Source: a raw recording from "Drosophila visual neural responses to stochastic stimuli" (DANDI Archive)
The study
The authors alter ion channel expression in single cell types of the fly motion-detection circuit and ask how the timing of excitatory and inhibitory inputs sets the speed tuning of the direction-selective cells T4 (light edges) and T5 (dark edges). T4 receives excitation from Mi1 and Tm3 and inhibition from Mi4 and CT1.

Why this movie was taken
It is one of many recordings, from manipulated and control flies, collected to compare T4/T5 responses. This living female carries RNAi against the potassium channel slowpoke in Tm3. T4 and T5 in the optic lobe express GCaMP6f (brighter when calcium rises), imaged by two-photon at 930 nm. Left: fluorescence. Right: dF/F against each pixel's 25th percentile, -34.8% (black) to +314.5% (white). The clip covers 0 to 59.69 s (195 frames, about 0.31 s each, 4 raw frames averaged), raw frames 1-780 of 12762; times assume 13 Hz (a header says 3 Hz). Visual stimuli were used, but those shown here are not stored. Stripes or uniform flicker are probably stray stimulus light. Already motion-corrected, with possible jumps and black margins; smoothed by 1 px. Scale unknown; the picture may be rotated or mirrored. It was not chosen for its content and may be uneventful.

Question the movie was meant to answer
When and where, if at all, does T4/T5 calcium change during the session in a fly with this Tm3 manipulation?

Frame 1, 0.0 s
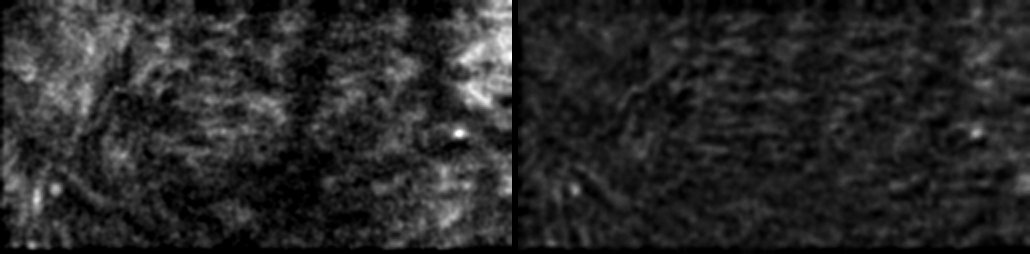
T4 and T5 neurons compute the direction of visual motion in the fly's optic lobe. T4 dendrites collect light-edge signals in the medulla and T5 dendrites collect dark-edge signals in the lobula; from other work, both send axons to four lobula plate layers, each tuned to one direction. T4 compares inputs from neighbouring points in space: Mi1 and Tm3 excite it, while Mi4 and CT1 inhibit it, and their relative timing sets which speeds drive it best. Here RNAi lowers slowpoke, a calcium-activated potassium channel that normally helps membranes repolarise, so Tm3's signals could change in size or duration. T5 does not rely on Tm3 in the same way, so a direct effect should fall mainly on T4.

At this moment the T4/T5 arbors appear to be near resting calcium. GCaMP6f reveals patchy, fine-grained neuropil with denser labelling toward two ends of the field, but dF/F stays close to baseline almost everywhere, including the close-up. A few compact spots, perhaps terminals or other processes with high resting signal, sit slightly above it, while the thin curved line along a neuropil border may be residual motion. The frame alone cannot separate T4 from T5 or identify the layers.

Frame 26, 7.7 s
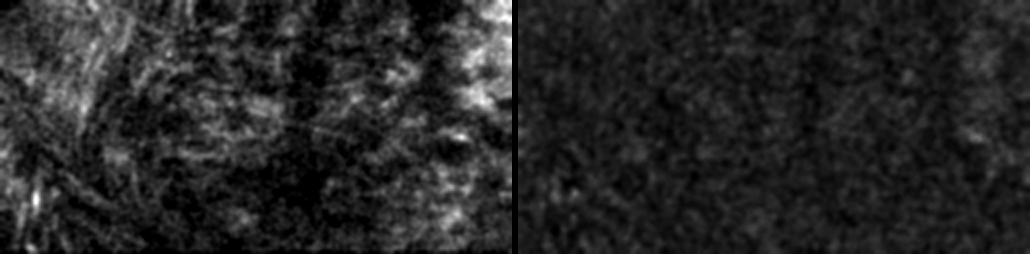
The T4/T5 arbors stay quiet for these first eight seconds. GCaMP6f reports no wave, no layer switching on and no lasting rise in dF/F. The densely labelled neuropil near one end keeps its patchy pattern, and its faint dF/F lift is no larger than the flicker between moments. The compact bright spot beside it dims, recovers and changes shape without a trend. That is more easily explained by slight tissue movement through the focal plane than by calcium transients, although small ones cannot be excluded.

The curved border line in dF/F is gone, which supports the earlier reading of residual motion.

Quiet is plausible for T4/T5, which from other work respond weakly unless an edge moves in their preferred direction, so perhaps no effective motion was shown. Slowpoke loss in Tm3 is not visibly causing large spontaneous bursts here, but a steady rise in resting calcium would be hidden, because each pixel is its own baseline.

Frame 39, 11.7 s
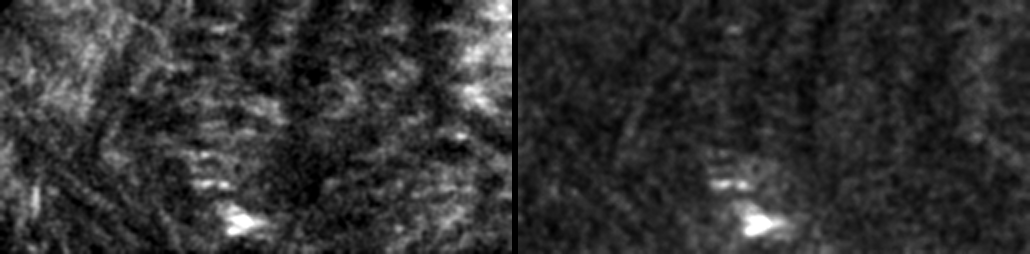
A local group of T4/T5 processes has just become active, the first clear calcium event of the recording, probably because a light edge has reached its patch of visual space. GCaMP6f stays at baseline until 11.1 s. At 11.4 s a beaded group lights at the edge of the field, and by 11.7 s the adjoining patch saturates dF/F, with a row of smaller spots just ahead of it. Each step took about 0.3 s, consistent with calcium entering through voltage-gated channels as the cells depolarise; the separate spots are probably terminals of neighbouring cells. The tissue stays in register, so movement cannot explain so large a gain.

The dim background also brightens, from about 9 s and again after 11.1 s, by a similar amount in weakly and strongly labelled areas. Stray light from a brightening display would do this, so the cells probably respond to an advancing light edge, as T4 should. In an unmanipulated CT1-driver fly from the same dataset, activity also begins at 11.4 s, so this event does not require slowpoke loss.

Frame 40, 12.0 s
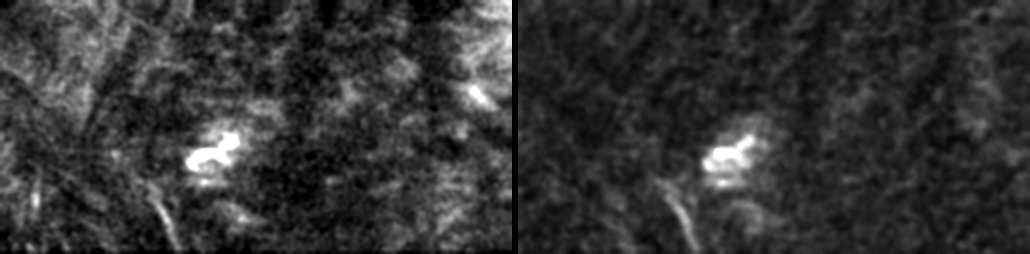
The T4/T5 response has advanced to neighbouring processes within 0.3 s. The first patch has dropped to about a third of its dF/F, while processes beyond the spot row, barely above baseline at 11.7 s, now saturate as a branched cluster. The row between them has dimmed to one main spot, and the rest of the neuropil stays near baseline.

This is how calcium should move if an edge crosses the retinotopic map and drives adjacent cells in turn. The first patch fell by half in about 0.2 s, which GCaMP6f can follow: its signal decay rate is reported as 1 to 5 per second at 20 °C, a half-time of roughly 0.14 to 0.7 s (PMC5138832). The background light is still rising, and the dense far-end neuropil keeps its pattern and position.

A bright strand has appeared in the fibre region beside the cluster. It is probably an axon of the active cells, although a slight shift could have brought it into view.

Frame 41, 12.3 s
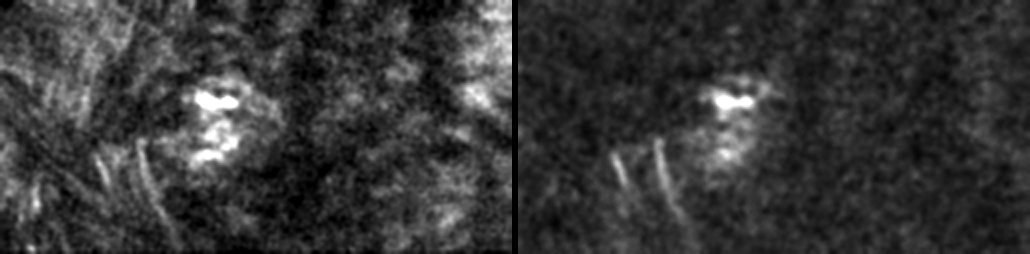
Activity has passed on to a further group of T4/T5 processes. GCaMP6f now saturates dF/F in a pair of joined spots beyond the 12.0 s cluster, on the side away from the first patch. The old cluster has dimmed but keeps a patchy glow and one brighter spot, as expected if its calcium is clearing while its neighbours depolarise. The active site has moved steadily through adjacent arbors since it entered at the field's edge at 11.4 s, while the background light kept rising, so an edge crossing the retinotopic map explains it better than random firing.

Two thin, roughly parallel processes now stand above baseline, one newly apparent. They lie in the fibre region beside the active arbors and are probably axons of neighbouring cells carrying the same signal. The far-end neuropil keeps its pattern and position, so a focus shift is a weak explanation, though a small local one cannot be excluded. The cells may be T4, but the label does not separate them from T5, and one sweep cannot show what slowpoke loss does.

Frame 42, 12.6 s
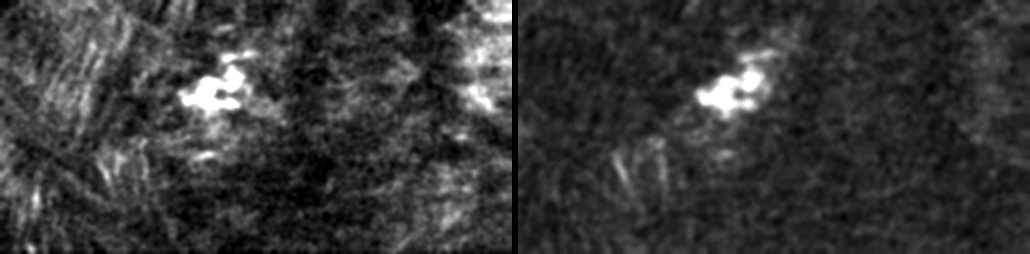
The T4/T5 response keeps advancing at the same pace while its newest group recruits close neighbours. The joined pair seen at 12.3 s has become a broad, lobed cluster that saturates GCaMP6f dF/F, with two dimmer spots just beyond its leading side. The centre of activity has moved as far in this step as in the last, so although the active region overlaps its previous position, the front has not slowed. The overlap is expected when fresh input ahead meets calcium that has not yet cleared behind; saturation hides the peak.

The 12.0 s cluster has faded to a weak glow and one small spot, about 0.6 s after it saturated, a plausible time for calcium and GCaMP6f to recover.

The thin processes have dimmed with it, as axons of the cells behind the front should. The far-end neuropil is in register and keeps its pattern, so the change does not need a shift of focus. Nothing yet isolates an effect of slowpoke loss.

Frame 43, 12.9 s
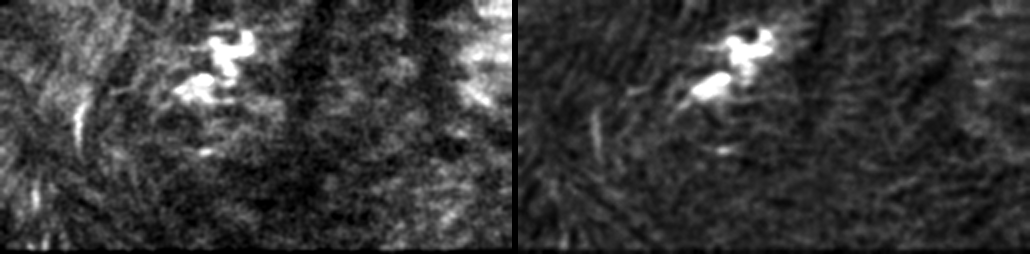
Calcium activity has advanced into the next group of T4/T5 processes. The two dim spots that lay just beyond the leading side at 12.6 s now fall within a branched cluster that saturates GCaMP6f dF/F. Behind it, the near lobe has faded to a few weaker spots, while the trailing part of the previous group stays saturated as a smaller, elongated body. Lingering calcium and slow GCaMP6f decay could explain that persistence, though continued input could too.

The front keeps its direction as the background light approaches its highest level, which fits a light edge still crossing the retinotopic map.

The tissue also moved slightly, and fine ripples cover dF/F. A single curved strand has replaced the thin parallel processes, farther along the fibre region in the direction of the advance. It may be the axon of a newly driven cell, though this small movement could also have brought it into view. The shift is far smaller than the distance the front has travelled, so it cannot produce the sweep.

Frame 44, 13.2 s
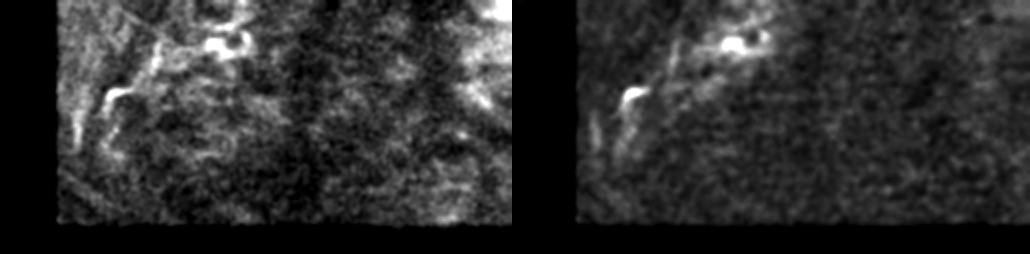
The T4/T5 response is still advancing, even though this moment contains a large displacement of the tissue. Registration had to move the picture by about a tenth of the field, leaving wide margins, either because the brain lurched or because the earlier alignment slipped. Once moved back, the dense far-end neuropil lines up again, and the active group lies farther along the same path, close to the edge of the field. A sweep of calcium through neighbouring arbors therefore continues across the jump.

The trailing elongated body has fallen from saturation to weak patches. The leading group is a bright spot joined to a dim ring, probably branches around an unlabelled gap, though a cell body with a GCaMP6f-poor nucleus is possible.

A bent, beaded neurite has appeared beside the persisting curved strand, farther along the fibre region than the strands before it. It could be the axon of a newly driven cell, or it could have come into focus, since a displacement of this size may include some change in depth.

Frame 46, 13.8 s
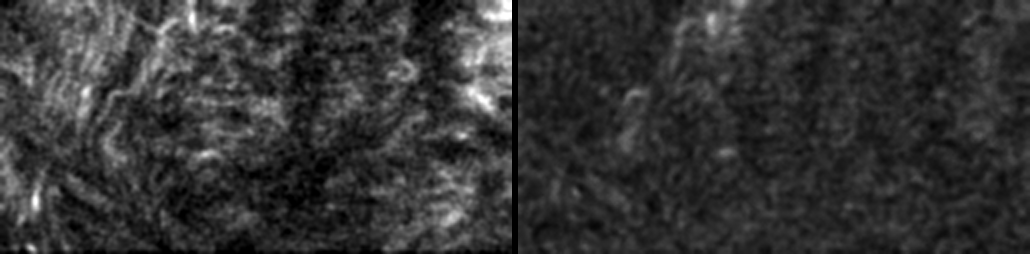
The T4/T5 response runs out of this field as its front reaches the edge opposite the one where it entered. The ring-and-spot group has given way to one moderate spot and a weak glow there; its last saturated parts lay at that edge at 13.5 s. The sweep covered about four fifths of the field in some 2.4 s, and cells beyond the edge may go on responding out of view.

The bent neurite keeps its course as it fades, appearing at 13.5 s as a longer, nearly continuous process and at 13.8 s as a thin line barely above baseline. It outlasts the large displacement, which had mostly ended by 13.5 s, so clearing calcium in an axon is at least as likely as a slow return in depth.

The dense far-end neuropil stays in register with little dF/F change, so the response was confined to the swept arbors. An unmanipulated CT1-driver fly shows a sweep at nearly the same times, from 11.4 to about 14 s, so the sweep itself is not a product of slowpoke loss.

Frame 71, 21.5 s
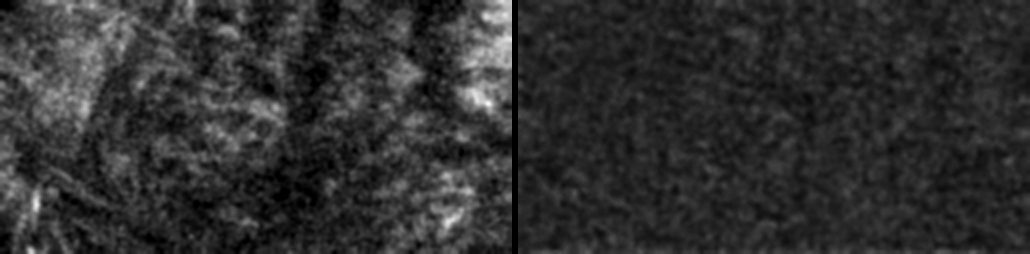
The T4/T5 processes have gone back to rest, although the display probably stays bright. The bent neurite and the spot at the edge of the field are gone by 14.8 s. GCaMP6f dF/F then holds near baseline, with no rebound and no second sweep. One small spot on the swept path, still moderate at 14.2 s, flickers weakly for several seconds and is gone by 21.5 s; it may be a terminal with lingering calcium or a bright process that drifts in depth.

The background light keeps its raised level until about 20.9 s, then starts to fall. If it reports the display, these cells answered the passage of the edge and not the steady brightness behind it, which is what motion detectors should do: T4 responds to moving brightness increments and T5 to moving decrements (PMC5582866).

The tissue keeps its position and pattern through this rest, so the quiet is not caused by loss of focus. The absence of prolonged after-activity is a property of this one fly and does not by itself test the effect of slowpoke loss.

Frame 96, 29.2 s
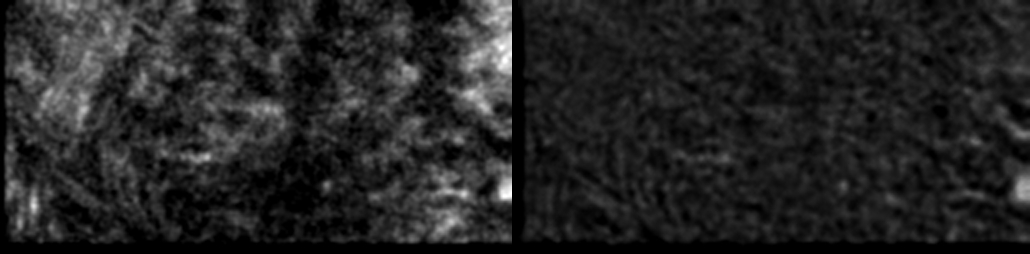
A weak, brief T4/T5 response appears at 23.7 s, probably to a dark edge. The background light falls in two steps, from about 21 to 22 s and from 24 to 26 s. At the pause between them, GCaMP6f shows a compact patch, with a fibre raised in the neighbouring neuropil. The patch lies where the first sweep was at 11.4 to 11.7 s, reaches over half the dF/F scale and is nearly gone by 24.0 s. Falling light should favour T5, though the label cannot confirm it. Unlike the first response, it does not visibly spread here. In another slowpoke-RNAi fly and an unmanipulated CT1-driver fly, activity sweeps across the field at about this time, which supports a visual cause.

The population is otherwise at rest. The compact spot at the field's edge at 28.9 and 29.2 s is a different matter: paired bright and dark bands surround it, and the tissue has slipped slightly, so a bright structure sliding into view is likelier than calcium. A weak glow at that place around 26.8 s and two small spots at 25.2 s came and went without spreading.

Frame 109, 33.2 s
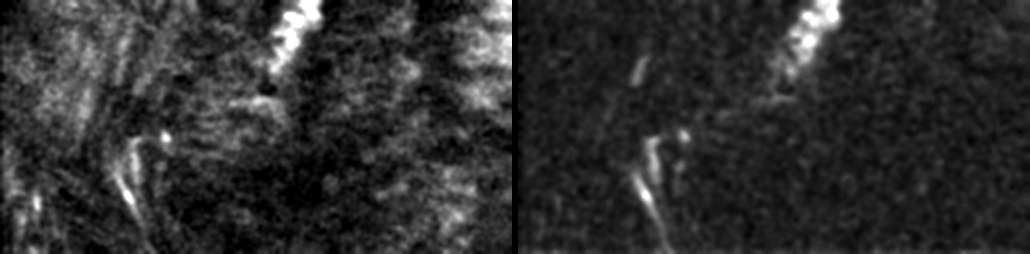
A second wave of T4/T5 activity has begun, at the edge of the field where the first sweep left. GCaMP6f shows a faint glow there at 32.6 s and a saturated group at 32.9 s; by 33.2 s a beaded column, probably terminal swellings, reaches inward from it. The background light began to rise again at about 32 s, so another light edge is probably entering. The column lies in a band beside the one that carried the first sweep and nearer the dense far-end neuropil.

A bent neurite, a bright spot and a faint connecting trace rise too, probably axons of the active cells, though continuity is not certain. The tissue stays in register, so movement is a weak explanation. A fibre and then a patch of the opposite dense neuropil brightened weakly at 31.7 to 32.3 s, perhaps an earlier response to the same stimulus.

The edge spot at 29.2 s was gone by 30.2 s without spreading. The CT1-driver control also starts a wave at 32.9 s, so slowpoke loss does not set this event's timing in any obvious way.

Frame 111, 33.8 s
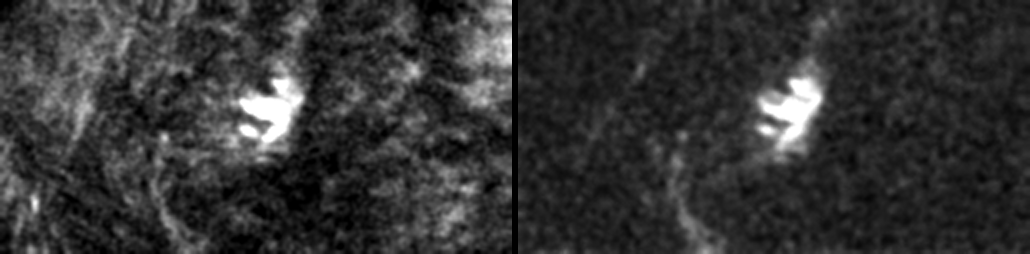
Activity is passing from one group of T4/T5 processes to its neighbours, and this time it runs in the opposite direction to the first sweep. GCaMP6f still marks the beaded column at 33.5 s, but a mesh of fine branches has lit up at its inner end. By 33.8 s that mesh is a saturated, lobed cluster, plausibly the terminals of several cells, while the column has nearly faded. The neurites change in parallel: the bent pair dims as a separate process beside it brightens, then weakens, as axons of successive cells would.

The reversed wave travels in a band beside the earlier one with very little overlap. From other work, T4 and T5 axons sort by preferred direction into four lobula plate layers (PMC5582866), so the two bands are probably layers tuned to opposite directions, driven by edges moving opposite ways.

The far-end neuropil stays in register, and the column fades no faster than GCaMP6f can report, so calcium explains the change better than processes sliding through focus. T4 and T5 still cannot be separated.

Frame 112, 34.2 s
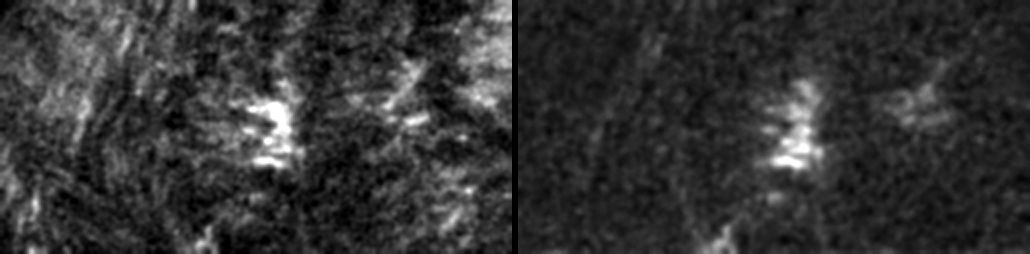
Activity in this T4/T5 band is still moving onward, away from the field's edge where the beaded column first lit. GCaMP6f has fallen from saturation to a moderate glow in the upper lobes, nearest that column, while a short bar at the opposite end now saturates dF/F where there was only a weak spot at 33.8 s. A fainter spot has appeared just beyond it. Falling calcium behind and rising calcium ahead fit neighbouring terminals driven in turn as an edge crosses their map.

A second, separate group of fine branches has also brightened moderately, between this cluster and the dense far-end neuropil, with a thin neurite leading into it. It lies in a third band and could be another layer, or another arbor, responding to the same stimulus, so more than one set of cells is involved.

The bent neurites have faded except for a spot at the field's edge, again in step with the front. The tissue stays in register, so depth shifts are not needed, and slowpoke's role cannot be judged from this fly alone.

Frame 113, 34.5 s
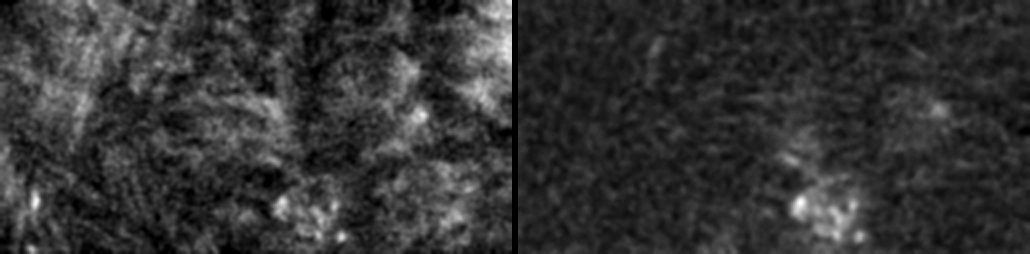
The T4/T5 wave has reached a new group, a loose ring of terminals or fine branches farther from where the beaded column lit. The old cluster has dropped to a weak glow with one short bar, losing a little over half its signal in about 0.3 s, which is within the range of GCaMP6f decay. The second group has shrunk to one modest spot and the neurite at the field's edge has faded as well, as expected once an edge has passed the cells they belong to.

The ring's brightest spot is on its near side, and the whole ring lies farther along the direction the activity has been taking since 32.9 s. The dense far-end neuropil remains in register, so a depth shift is a weaker explanation than calcium moving on.

The ring is not the structure seen at 13.2 s, which lay near the opposite edge of the field and in the neighbouring band. These are probably different cells, reached by edges moving in opposite directions.

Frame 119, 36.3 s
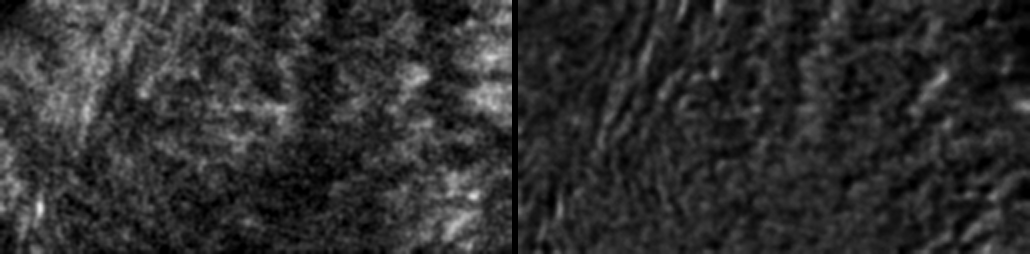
The T4/T5 wave leaves the field within about a second. By 34.8 s the ring has lost about half its GCaMP6f signal and a bright spot remains farther along the same path, at the edge opposite the beaded column. That spot has nearly gone by 35.1 s, and dF/F is flat from 35.4 to 35.7 s. The first sweep entered at this edge, so the second has retraced the field in reverse, crossing it in about 2.2 s, close to the first sweep's 2.4 s. Activity may continue beyond view. In an unmanipulated CT1-driver fly the sweep also reverses between these two episodes.

From 36.0 s the tissue slips: by 36.3 s, paired bright and dark bands outline fibres and neuropil across the field. This is a much larger residual shift than any during the 33 to 35 s wave, yet no cluster appears. Movement alone therefore does not create these bright groups, which supports reading the waves as calcium. No after-activity remains.

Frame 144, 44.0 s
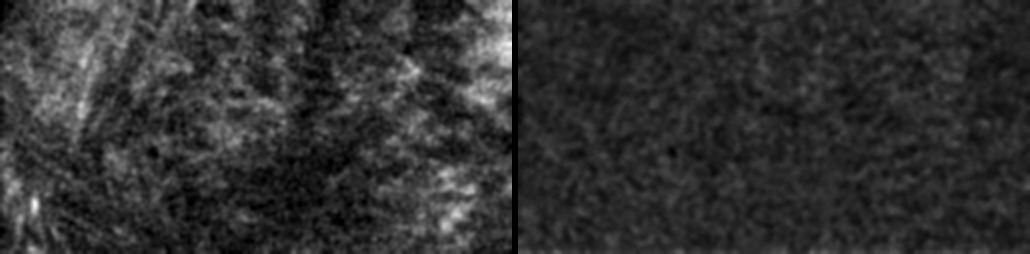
The T4/T5 population in view rests through this interval, with no third wave. The background light climbs again from about 35.7 to 37.5 s and then stays high until about 43.5 s, so the display probably kept brightening and then held. An edge crossing visual space that this plane does not represent would brighten the background without driving these cells, and steady light should not drive them either.

The slip seen at 36.3 s is as large at 36.6 s and settles over the next second or so, when faint paired bands run through the fibres. A spot at the field's edge beside the far-end neuropil, at 37.2 s, comes with that slip, so it is probably a bright structure sliding into view. From about 38.8 s GCaMP6f dF/F is almost uniformly flat.

The processes that lit at 33 to 35 s leave no recognisable trace now that the tissue is steady, as expected if they lie in this plane but are dim at resting calcium. Brief responses separated by long rest argue against sustained firing in these cells.

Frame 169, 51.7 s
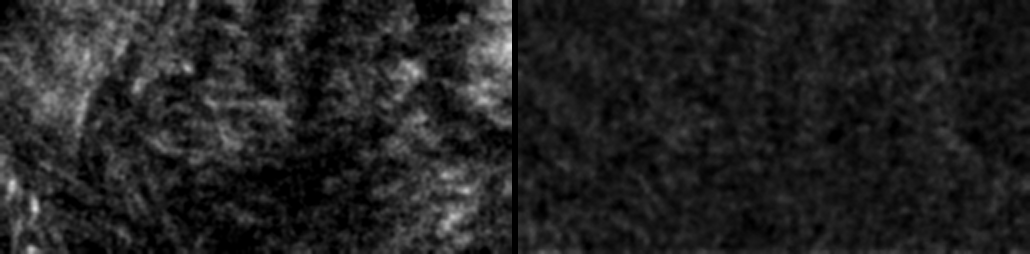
A weak, brief T4/T5 response appears at 45.5 s, probably to a dark edge. GCaMP6f shows a small group of spots that reaches over half the dF/F scale, is a faint glow at 45.8 s and does not spread further. It lies where the second wave's beaded column was, so an edge moving the second wave's way may have driven the same band. The background light falls in two steps, from 44 to 46 s and from 47 to 50 s, by about as much as it rose; that fits a darkening display better than bleaching, and falling light should favour T5. An unmanipulated CT1-driver fly shows a strong sweep from 45.2 s in its own second direction, although another slowpoke-RNAi fly shows little. The brain slipped at 44.9 s but had settled before the spots appeared.

A compact spot at the field's edge beside the dense neuropil, at 46.5 to 46.8 s, is different: it recurs at the site seen at 29.2 and 37.2 s and is probably a bright structure sliding into view. Otherwise the population rests, and the slip at 48.0 s produces no response.

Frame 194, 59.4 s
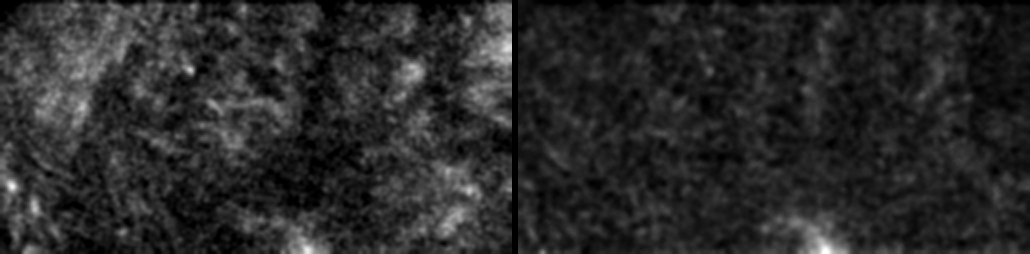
A compact T4/T5 group at the field's edge, lying between the two dense neuropils, has become active, the first strong response since about 35 s. GCaMP6f stays near baseline through 58.8 s, with at most a trace at 59.1 s; by 59.4 s a spot there saturates dF/F, with a soft arched glow to one side. The rise therefore took about 0.3 to 0.6 s, fast enough for calcium entering terminals or neighbouring branches.

The background light has been rising again since about 56 s, so a light edge is probably entering once more. The spot lies at the edge where the first sweep entered and covers much of the same arbors as the 11.4 s group, 48 s later.

The tissue has moved little since a slip at 56.0 s, which produced no response, and the main neuropil patches hold their pattern. A depth change is therefore a weak explanation, though the diffuse glow could come partly from a process slightly out of focus. The recurrence argues for a repeated stimulus instead of spontaneous firing.

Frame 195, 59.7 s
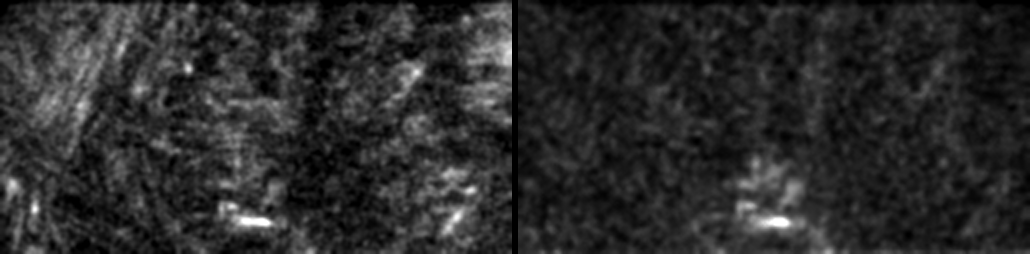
A third T4/T5 wave is under way as the clip ends, and it repeats the start of the first. Within about 0.3 s the spot at the field's edge has almost faded, while a short bar just inside it saturates GCaMP6f dF/F beneath a loose crown of moderate lobes, probably terminals of several cells. Activity has stepped inward from the same edge, in the first sweep's direction and through much of the same arbors, as it did between 11.4 and 11.7 s. The tissue is nearly in register, so neighbouring cells driven in turn by a light edge explain this better than a depth shift.

The crown is not the ring of 13.2 s, with which it shares no area, and it overlaps the 34.5 s ring only slightly.

Across this minute, strong responses were brief, local and locked to rises in background light, and they occurred at similar times in a second slowpoke-RNAi fly and an unmanipulated CT1-driver fly. T4/T5 can therefore still signal moving edges in order here; whether slowpoke loss in Tm3 alters their speed tuning cannot be judged.

